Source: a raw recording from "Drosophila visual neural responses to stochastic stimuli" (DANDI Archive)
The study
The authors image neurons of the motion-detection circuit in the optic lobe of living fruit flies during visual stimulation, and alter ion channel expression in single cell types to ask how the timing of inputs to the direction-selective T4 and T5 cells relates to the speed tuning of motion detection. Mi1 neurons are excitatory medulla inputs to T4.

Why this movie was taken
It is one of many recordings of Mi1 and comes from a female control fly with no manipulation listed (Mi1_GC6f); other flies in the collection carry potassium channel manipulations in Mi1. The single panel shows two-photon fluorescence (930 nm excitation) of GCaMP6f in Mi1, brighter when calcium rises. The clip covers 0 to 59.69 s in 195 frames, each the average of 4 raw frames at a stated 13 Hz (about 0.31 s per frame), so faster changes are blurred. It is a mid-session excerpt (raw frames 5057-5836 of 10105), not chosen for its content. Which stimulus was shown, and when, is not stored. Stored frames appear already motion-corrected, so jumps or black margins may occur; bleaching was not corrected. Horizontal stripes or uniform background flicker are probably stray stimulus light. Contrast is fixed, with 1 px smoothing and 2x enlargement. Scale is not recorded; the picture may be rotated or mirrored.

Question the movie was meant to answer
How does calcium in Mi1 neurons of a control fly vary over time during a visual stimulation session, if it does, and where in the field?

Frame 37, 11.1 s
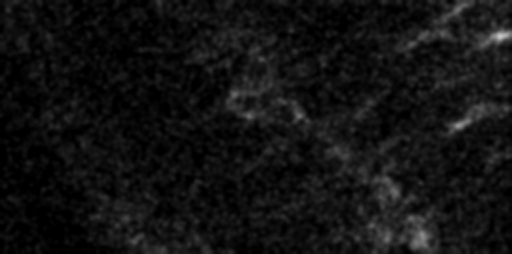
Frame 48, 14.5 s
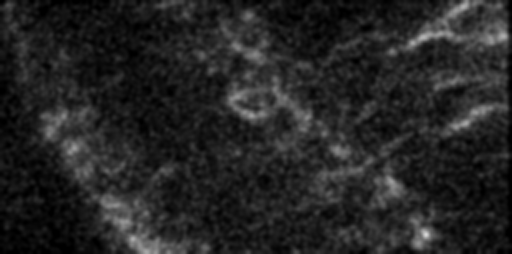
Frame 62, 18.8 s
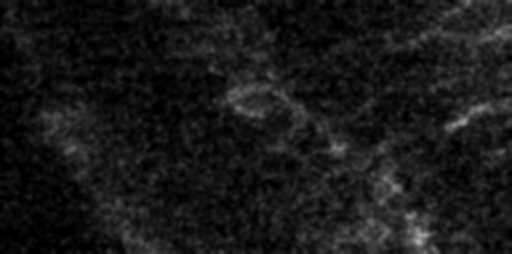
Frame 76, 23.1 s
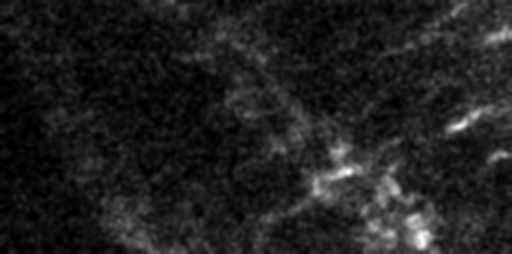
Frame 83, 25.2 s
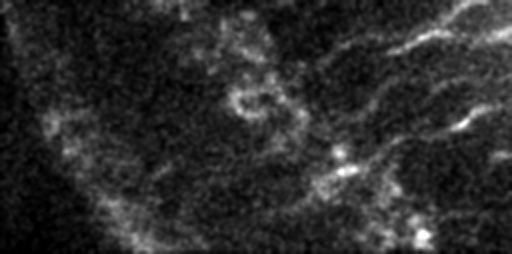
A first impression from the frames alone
A brief flare of Mi1 signal followed by a fast drop recurs almost exactly every ten seconds, more regularly than the onsets. Seen in frames and notes: the loop, usually with the second band, flares at about 8.3, 18.2-18.5, 28.3, 38.2-38.5, 48.3 and 58.5 s. Each flare is followed by a loss within roughly 0.3-0.6 s (drops near 8.9, 18.8, by 28.9, 38.8, 48.6 and 58.8 s). These times are about 10 s apart with scatter near one or two frames. The onsets listed in the summary (3.4, 13.8, 24.3, 33.5, 43.7, 54.2 s) are spaced 9.2-10.5 s apart. The notes treated each flare as a separate doubtful fluctuation. Inference: the bright phase may end at a clocked event, with a transient rise in light or contrast just before L1 inhibition returns, while the onset is a slower or state-dependent build-up. The alternative is a stimulus-locked brain movement that briefly improves focus. Only six repeats exist, and the flare times were picked by eye from many fluctuations.

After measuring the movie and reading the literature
Fly visual neurons dim every ten seconds
In four of six flies, calcium in Mi1 visual neurons rises and falls on a ten-second cycle, probably set by the visual stimulus; a special flare just before each dimming is at best borderline in one structure of one fly and was not detected in the three other cycling flies.

Mi1 cells carry light-increment signals to the T4 motion detectors. The first reader saw a loop of Mi1 arbor flare and then dim about every ten seconds in this control fly, and proposed that the dimming is clocked while the brightening is slower or state dependent.

Two decisive tests could not be run: alignment to the stimulus log and analysis of the whole session. Everything about cause is therefore inference.

What is seen is a ten-second cycle in four of six flies, this one plus one control and two with potassium channel manipulations. Here 10.0 s is the strongest of all periods from 4 to 20 s in blocks chosen only by brightness, and the phase holds from the first half of each clip to the second in all four flies. One upper axon region drops with 0.09 s scatter about a 10.01 s period. One fly lacks the cycle, and another shows only irregular waves near that period.

That dimming is more regular than brightening is not general. It holds in four of six regions here by one fit and fails in the loop and one part of M1. Brightening follows the same 10.0 s period, and two of three other cycling flies have the steadier onset.

The flare is visible in the loop in six of six cycles but exceeds the other peaks of its phase in two. Searched tests disagree: p=0.35 and, with a cleaner design, p=0.033 in the loop and nothing in five other regions. That does not survive correction. The tests miss most flares below 1 SD. In three other cycling flies no consistent flare was found, though single cycles do rise before the drop. I read it as mostly the last stimulus-driven fluctuation cut off by the epoch's end, but a weak local event in this fly is not excluded.

Bright-phase fluctuations scale roughly with the mean and are shared across the arbor. Lateral motion does not track them here; axial motion is untested. Dark areas also brighten somewhat.

Processing: averaging four raw frames cannot make a ten-second cycle, but it limits timing to 0.31 s and could turn faster activity into an apparent flare. The excerpt gives only six cycles, and the period assumes the stated 13 Hz rate. A single optical plane leaves focus changes open.

The nearest opened paper, PMC10256145, concerns Mi1 contrast normalisation and describes earlier work with noise switching between low and high contrast. The source paper could not be opened. A probably stimulus-gated Mi1 cycle is ordinary; only the borderline loop flare would be new.

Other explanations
1. Special transient of light, contrast or Mi1 activity at epoch end, about 12%. For: loop in 6 of 6 cycles, p=0.033 in the cleaner search. Against: 5 of 6 regions not significant; p=0.35 in the first search; median block flare at the matching frames 0.03, 0.03 and -0.10 SD in three other flies, 0.24 here. Individual cycles in other flies do rise by over 1 SD (3 of 5 in 15982732, 1 of 5 in 15983245), as 3 of 6 do here, so such rises are common but not consistent.
2. Stimulus-locked movement or focus change, about 8% for the flare. Against: mean registration jump at flares 1.28 vs 1.47 px overall; trace-shift correlations 0.03 and -0.06; position in bright and dark phases within 0.2 px here. Larger shift differences in 15982732 (about 1 px) and its trace-shift correlation of -0.44 go against that fly as clean evidence. Axial movement untested.
3. Stray light, about 5%. For: darkest blocks brighten 1.45x with the cycle and also fluctuate more (2.41x). Against: tissue 2.29x; the brightest axon and blob hardly carry the cycle.
4. Endogenous 10 s rhythm, under 3%: same period in four flies, sub-frame regularity in one axon region.

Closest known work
Nearest opened: PMC10256145, Mi1 and Tm3 GCaMP6f with contrast normalisation. Same: Mi1 calcium under changing stimulation. Differs: 1 s steps, M10 terminals, no 10 s cycle or pre-offset flare in the passages read. It describes Matulis et al. 2020 as full-field stochastic binary noise switching between low and high contrast, a plausible source of such a cycle.
PMC7003801 (Matulis 2020): not open; its switching period is unverified.
PMC8967382 (opened): 10 s luminance flashes in lamina L1-L3, and mention of fast contrast adaptation in Mi1; differs in cells.
PMC8371135 (opened): ternary noise after gray; Tm9 and T5, not Mi1.
PMC8725177: not open.
Left as new: only the unproved loop flare.

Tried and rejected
Frozen-noise repeat: cycle-to-cycle correlations averaged -0.10 to 0.06, although single pairs reached 0.71-0.75; not supported. Lateral shift as cause: not associated here. Flare as an event confined to the loop's brightness: fluctuations are shared, yet only the loop reaches nominal significance; unresolved. Onset/offset jitter as a general rule: 15982732 off 0.46 vs on 0.23 s, 15983245 0.30 vs 0.25, 15982439 0.19 vs 0.91 where the last cycle has no onset; rejected. Identical neighbouring frames: none; saturation under 0.4% of pixels. One script crashed and was rewritten. The earlier flare test in other flies used blocks chosen for 10 s modulation; it was repeated with blocks chosen by brightness. Earlier draft reported only p=0.35 as the searched result in its summary; the later p=0.033 is now given beside it.

